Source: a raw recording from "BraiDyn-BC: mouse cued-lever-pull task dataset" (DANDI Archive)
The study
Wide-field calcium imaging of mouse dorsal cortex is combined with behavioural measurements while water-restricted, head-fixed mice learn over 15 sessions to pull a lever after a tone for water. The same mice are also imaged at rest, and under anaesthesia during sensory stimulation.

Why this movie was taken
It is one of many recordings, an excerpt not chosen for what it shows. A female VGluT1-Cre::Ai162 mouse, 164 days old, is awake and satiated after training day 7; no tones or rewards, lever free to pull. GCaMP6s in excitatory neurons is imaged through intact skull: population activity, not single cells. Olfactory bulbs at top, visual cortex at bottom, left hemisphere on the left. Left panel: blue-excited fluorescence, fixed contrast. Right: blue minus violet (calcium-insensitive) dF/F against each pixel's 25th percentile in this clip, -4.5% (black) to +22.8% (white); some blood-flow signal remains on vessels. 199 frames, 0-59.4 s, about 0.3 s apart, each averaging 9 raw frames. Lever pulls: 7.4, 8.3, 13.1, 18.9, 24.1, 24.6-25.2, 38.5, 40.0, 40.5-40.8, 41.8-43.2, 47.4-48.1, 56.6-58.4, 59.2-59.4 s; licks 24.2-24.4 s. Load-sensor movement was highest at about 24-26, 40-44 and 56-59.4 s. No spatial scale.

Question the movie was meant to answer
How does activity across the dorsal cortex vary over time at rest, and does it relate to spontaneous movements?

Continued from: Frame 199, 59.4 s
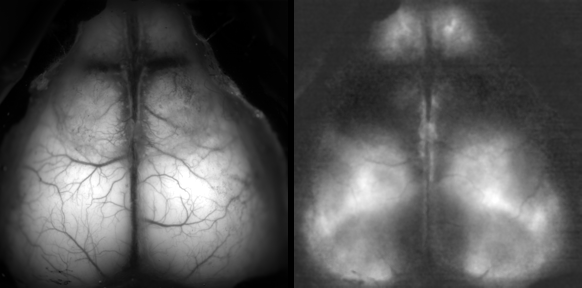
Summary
Excitatory neurons across the dorsal cortex work as a coupled network, probably through corticocortical, callosal and thalamic links, and GCaMP6s reports their pooled calcium. At rest the network never settled. Low periods (0, 5.4, 30.6 s) alternated with mostly bilateral activations, many lasting about 0.3-2 s. Visual cortex surged at 16.2, 20.4, 27.6, 31.5, 35.1 and 54.6 s, often with medial frontal and retrosplenial cortex, while limb somatosensory cortex rose less, as at 33.6 s. Frontal activity often outlasted these surges (17.1, 21.0 s), but it was also rising before some of them (15.9, 20.1, 31.2 s), and at 36.0-36.9 s activity moved from front to back, so there is no fixed order.

Around larger movement bouts, limb somatosensory and visual cortex and the olfactory bulbs became active while anterolateral frontal/motor cortex fell to or below baseline (25.8, 39.0-43.2, 48.3, 57.6-59.4 s). Retrosplenial cortex fell in the first three but stayed modestly raised in the last. The state ended within about 1-3 s of movement subsiding after the first two bouts. Paw and body feedback, arousal and sniffing probably combine to produce it. Midline vessels brightened at bout onsets without sideways brain shift, so axial movement or blood volume may contribute there.

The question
Partly answered. Resting activity varies strongly within seconds, and much of it needs no lever pull: 16.2, 27.6, 33.6 and 35.1 s show strong activation with none near. Larger movement goes with a different, recurring pattern, clearest at 43.2 and 59.4 s. The movement record averages 2 s, so whether the pattern starts before the lever, as at 56.4 s, cannot be told. Isolated pulls gave small, variable cortical responses, but the bulbs were bright after each (8.1, 13.8, 19.2 s). The bulbs tracked load-sensor movement best across this clip (rank correlation 0.79 over 2 s bins), and did so in three other recordings from the study (0.70-0.85). A few bouts cannot establish cause, whisking, pupil and paws are unseen, and motion or blood flow may distort amplitudes.

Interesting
1. Anterolateral frontal cortex fell while sensory cortex rose during movement (25.8, 43.2 s) and was most active at rest (21.0 s). Other awake mice show strong resting fluctuations there that shrink during locomotion, with paw areas active (PMC10592480), so inhibition or lost drive is plausible. Yet frontal signal rose weakly with movement in three other recordings from this study, so the drop is not general, and "below baseline" is relative to this clip. Test with violet traces shown separately, electrophysiology, and averages over many bouts.

2. The bulbs sometimes opposed resting cortical surges (dark at 16.2 s, brightening at 5.4 s) yet joined the movement state. The opposition is weak (correlation about -0.25 in low-movement periods) and absent in three other recordings; the movement link is robust. Sniffing could explain it. Test with nasal respiration recording.

3. Visual surges recruited both hemispheres, but the leading side changed (right at 16.2 s, left at 27.6 s). This suggests shared drive acting on fluctuating local excitability, with no fixed initiator. Sure of the asymmetry, unsure of the mechanism. Test with lag analysis of many events, eye tracking, and silencing of callosal or thalamic input.

